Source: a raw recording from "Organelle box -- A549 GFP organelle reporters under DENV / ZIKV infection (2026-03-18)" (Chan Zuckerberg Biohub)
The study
Live A549 human lung adenocarcinoma cells, each well carrying one GFP-tagged organelle marker, were imaged in 3D every 6 h on a spinning-disk confocal. There were two uninfected wells, one Dengue-virus well and one Zika-virus well per marker.

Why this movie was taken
It is one of 18 uninfected control fields with this marker (wells A1 and B1; this one is B1), for comparison with nine Dengue and nine Zika fields. It was not chosen for any event. Left: GFP-tagged MAP4, a microtubule marker, as a maximum projection that may not span the whole cell depth; gamma 0.7, and the brightest parts can saturate. Right: label-free phase, one plane, reconstructed from brightfield. Scale 0.353 µm per pixel. There are only four frames, at 0, 6, 12 and 18 h after the first, so cells can move, divide or detach unseen between them. Contrast is fixed across the set; bleaching, drift and focus are not corrected. Machine-predicted nucleus and membrane channels are not shown. Fields of one well may overlap and are not independent replicates.

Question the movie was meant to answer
Without virus, how do cell number, cell shape and the MAP4 signal compare across the four time points?

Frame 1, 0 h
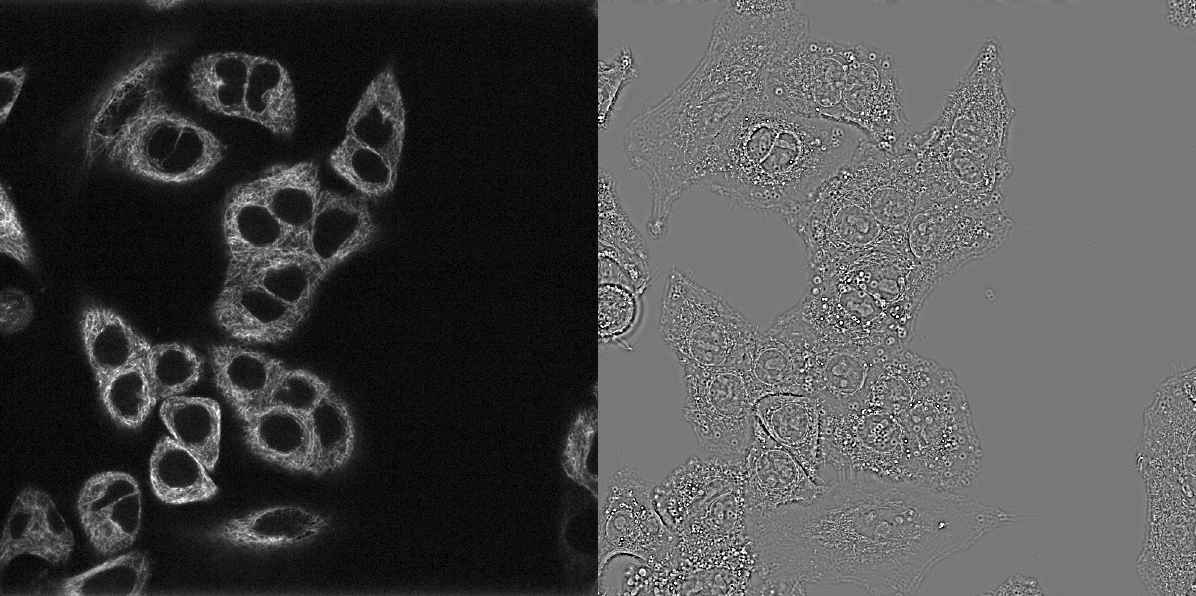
MAP4 binds along the sides of microtubules and stabilises them, so GFP-MAP4 outlines the interphase array that these A549 lung epithelial cells use to hold their shape, position organelles and move cargo. At mitosis, phosphorylation is known to loosen MAP4's grip (PMC12830715) as the array is rebuilt into a spindle. Flaviviruses remodel membranes around the nucleus, with microtubules arranged around those sites (PMC8699624), so this uninfected field shows what growth, crowding and time in culture do on their own.

At the start, about thirty cells, some cut by the field edge, cover roughly half of the field. MAP4 alone suggests separate clusters, but phase shows most of them already touching through thin lamellae in one open network, with bare gaps and free substrate left to fill. Nearly all are in interphase: dense, curving filaments surround nuclei that exclude MAP4, without one obvious radial focus. In a few cells, thin filament bundles cross the nuclear area, probably lying in nuclear folds or between paired nuclei. The lamellae reach well beyond the MAP4 network, most clearly in the flat cell below the main island; the projection may miss their thin basal layer, so this need not mean microtubules are absent there.

One cell at the left edge is round, with dim, speckled MAP4 and no visible spindle. It could be mitotic or detaching, and this frame cannot decide.

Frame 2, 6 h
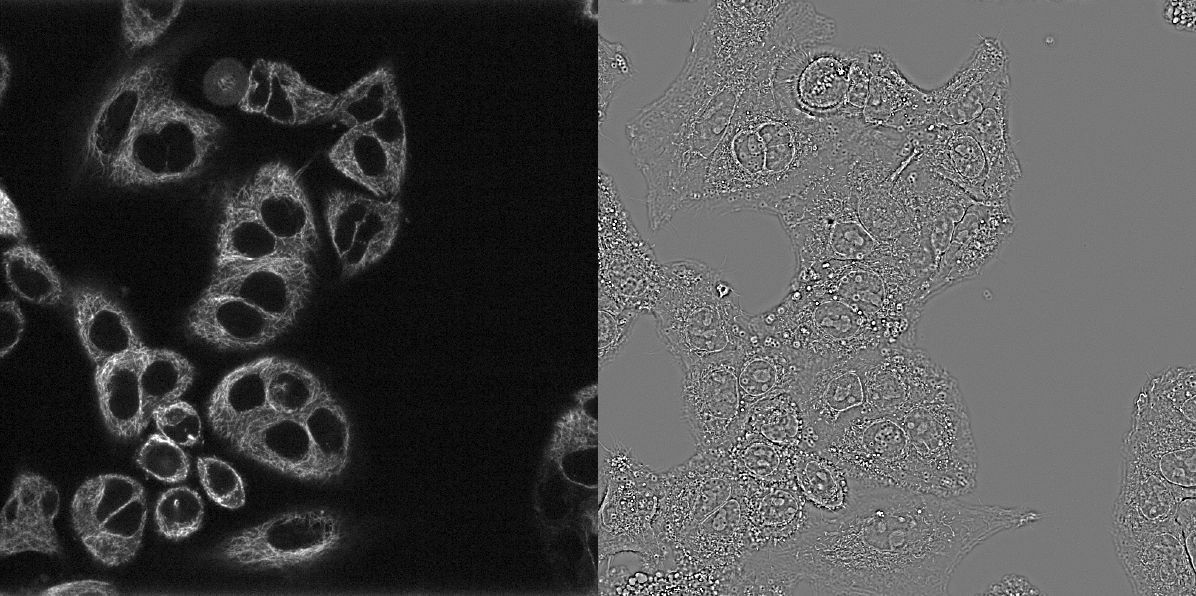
The island is growing by division. Where two adjoining cells with bright MAP4 sat at 0 h, four small, compact cells now sit, each with a closed nuclear outline and a thin, bright shell of microtubules. They are most likely two pairs of early-G1 daughters: each would start with about half the mother's volume and still be rebuilding its interphase array, so its filaments pack close to the cortex. Mitosis itself fell between frames, and a neighbour moving in could also contribute. Short bright MAP4 spots in some of them may be midbody remnants or dense microtubule bundles. The upper right group shows about five nuclei instead of three, from further divisions or lobed nuclei.

The round cell left undecided at the left edge has given way to two flat interphase cells, which favours mitosis over detachment. Another cell, from the upper pair, is now caught in mitosis. Phase shows a band of refractile bodies about 10 µm long across its middle, probably a metaphase plate, and short MAP4 streaks lie across that band while the rest of MAP4 is dim and diffuse. This fits a spindle, although its poles are not resolved, and MAP4 that has let go of the interphase array.

Most other cells keep their dense networks. The upper right margin stays put, but below it the large flat cell and the facing right-hand island approach each other, from about 48 to 26 µm apart.

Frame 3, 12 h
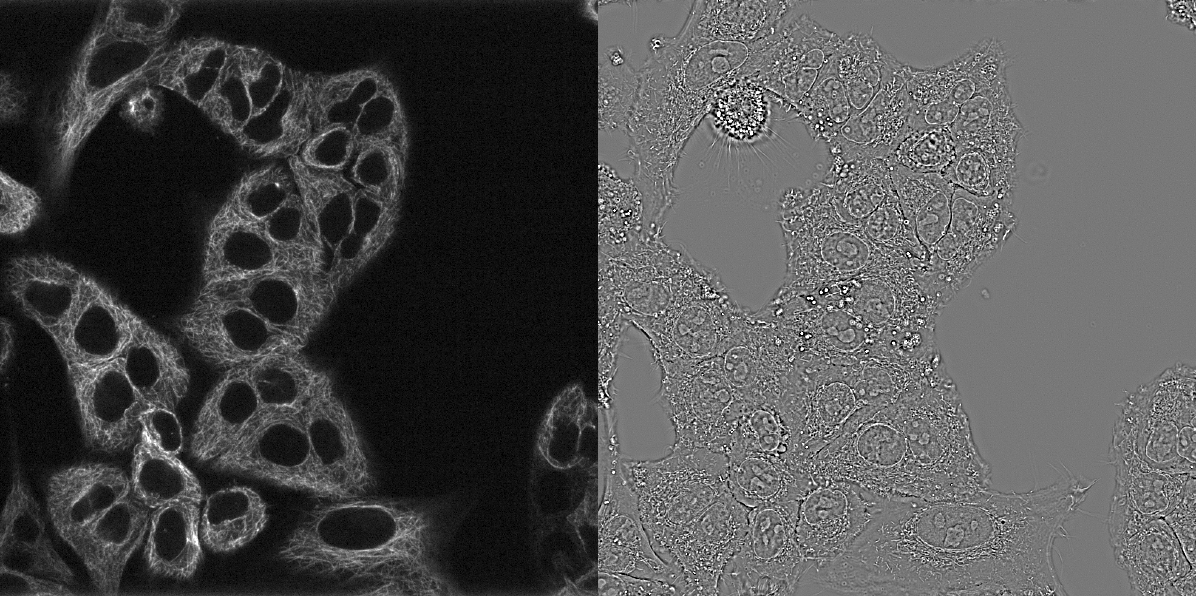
The cells keep dividing and their daughters spread out. The dim round cell of 6 h has gone, and two extra nuclei sit beside its neighbouring pair, as expected if it completed mitosis. Three smaller nuclei now fill the top of the central column where there were two, and two compact, bright-rimmed cells lie in the upper right group, probably new daughters. Three of the four small cells from 6 h are larger, with filaments reaching farther from the nucleus, as expected for G1 growth; one remains compact. The large flat cell has pushed its tip to within about 8 µm of the right-hand island, while the upper right margin still holds.

One area runs the other way. The flat cell with a lobed nucleus has vanished, and a round, granular cell sits nearby, anchored by retraction fibres beside newly bare substrate; the inner gap has widened from about 1,200 to 2,000 µm². Its patchy, locally bright MAP4 is unlike the diffuse signal of the earlier mitotic cell. It is probably that cell detaching or dying, though mitotic rounding is not excluded.

Across the field the visible MAP4 network now fills more of each cell, from about 43% to 54% of the area seen in phase. Other uninfected fields change alike over the same interval, so spreading of the arrays, a shared shift of the imaged layer toward the cell base, or both could explain it.

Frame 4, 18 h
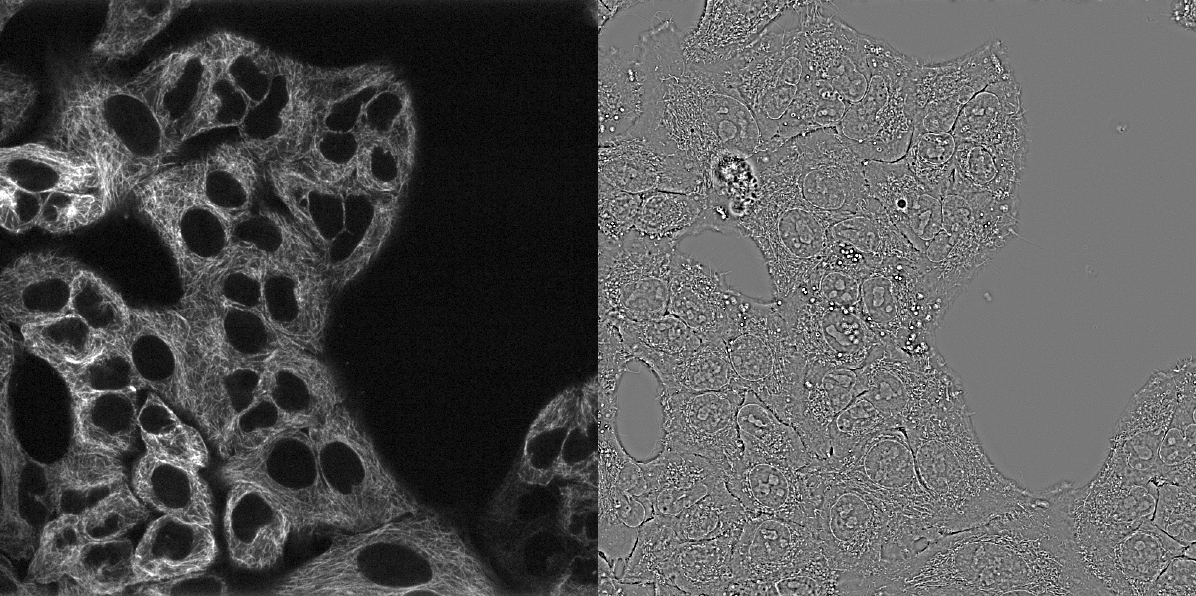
The cells have turned an open island into a nearly continuous sheet, by both division and movement. In the left island, four larger nuclei have become about six. One closely apposed pair is small, with irregular nuclei and MAP4-rich rims; another pair has a bright spot at its shared border, possibly a midbody remnant. The middle and lower groups of the central column each gain about one nucleus, and about four compact nuclei occupy the place of the lower-left pair. These are probably unseen divisions, though neighbours moving in could contribute.

The upper-left cell, the central column and cells from the left edge have moved into the inner gap, shrinking it from about 2,000 to 400 µm². The large flat cell below now meets the right-hand island, completing its approach since 0 h, while the upper right margin has barely moved.

The round cell of 12 h is now a broken, granular cluster with no clear microtubule network, which favours death over mitosis.

At the left edge, two adjoining compact cells carry bright MAP4 foci with radiating filaments, probably centrosomal arrays in recent daughters, though greater cell height could add brightness. Across 18 h, about thirty cells became about fifty, some entering across the field edges, while cell cover rose from roughly half to 70% of the field, so area per nucleus fell only modestly. Interphase networks are intact, and perinuclear MAP4 in cells followed throughout shows no general loss.

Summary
These A549 cells use a dense microtubule array, outlined by GFP-MAP4, to keep their shape and organise their interior. They rebuild it at each division, as the sheet fills by growth and movement. At 0 h, about thirty cells, most already touching through thin lamellae, were nearly all in interphase; one at the left edge was round with dim MAP4. By 6 h, two flat cells occupied its place, and four compact cells sat where two had been, both probably after unseen mitoses. Another cell was caught rounded up, with diffuse MAP4 and short streaks across a plate-like band, probably metaphase. By 12 h it had gone and extra nuclei lay nearby, while most of the four compact cells had enlarged and extended their arrays. A lobed-nucleus cell had apparently rounded up on retraction fibres, widening the inner gap; by 18 h only a broken, granular cluster remained, so it probably died. Neighbours had by then nearly filled that gap. The large flat cell and the right-hand island had drawn together in every interval and finally met, leaving about fifty crowded cells with intact networks. The upper right margin barely advanced.

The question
The movie answers this partly. Cell number, judged by nuclei and including cells cut by the edge, rises from about 32 at 0 h to 39, 42 and 52 at 6, 12 and 18 h; lobed or paired nuclei make each count uncertain by a few. Division probably explains much of this, but entry across the field edge also contributes, and one cell is probably lost (12 and 18 h). Cells cover about 51, 57, 62 and 70% of the field, so area per nucleus falls only by roughly 15%; compact probable daughters appear at 6, 12 and 18 h among cells that remain spread. Interphase MAP4 networks persist in every frame, without general loss: perinuclear MAP4 in cells followed throughout mostly varies by no more than about 20%. Mean brightness within the network dips slightly to 12 h and recovers at 18 h, when the brightest arrays are in compact cells. The network's visible area rises from about 41 to 66% of the cell area, most steeply after 6 h. Three other uninfected fields also rise, so arrays spreading, a shared shift of the imaged layer, or both may be responsible; projection, cell height and saturation limit comparison. This is one field without infected cells, so it shows no viral effect.

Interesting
1. MAP4-rich bundles cross the nuclear area of several cells, including the cell that probably died; phase suggests it had paired or deeply lobed nuclei at 0 and 6 h. Failed cytokinesis or microtubules indenting the nucleus could explain this. The bundles are clear; their cause and any link to death are guesses. DNA and lamin labels in 3D, imaged every few minutes, would test both.

2. Some compact cells stay bright in MAP4 for hours: one near the lower left island remains small and bright from 6 to 18 h, if it is the same cell. Slow spreading, high MAP4 expression or greater height could explain it. Confidence is low; tracking, summed 3D intensity and a tubulin label would separate these.

3. Refractile droplets persist around the nuclei of central-column cells in all four frames. They may be lipid droplets or vacuoles. Their persistence is fairly certain, their identity is not. Neutral-lipid and lysosome dyes would tell, and give a baseline, since flaviviruses are known to interact with lipid droplets (PMC11051834).

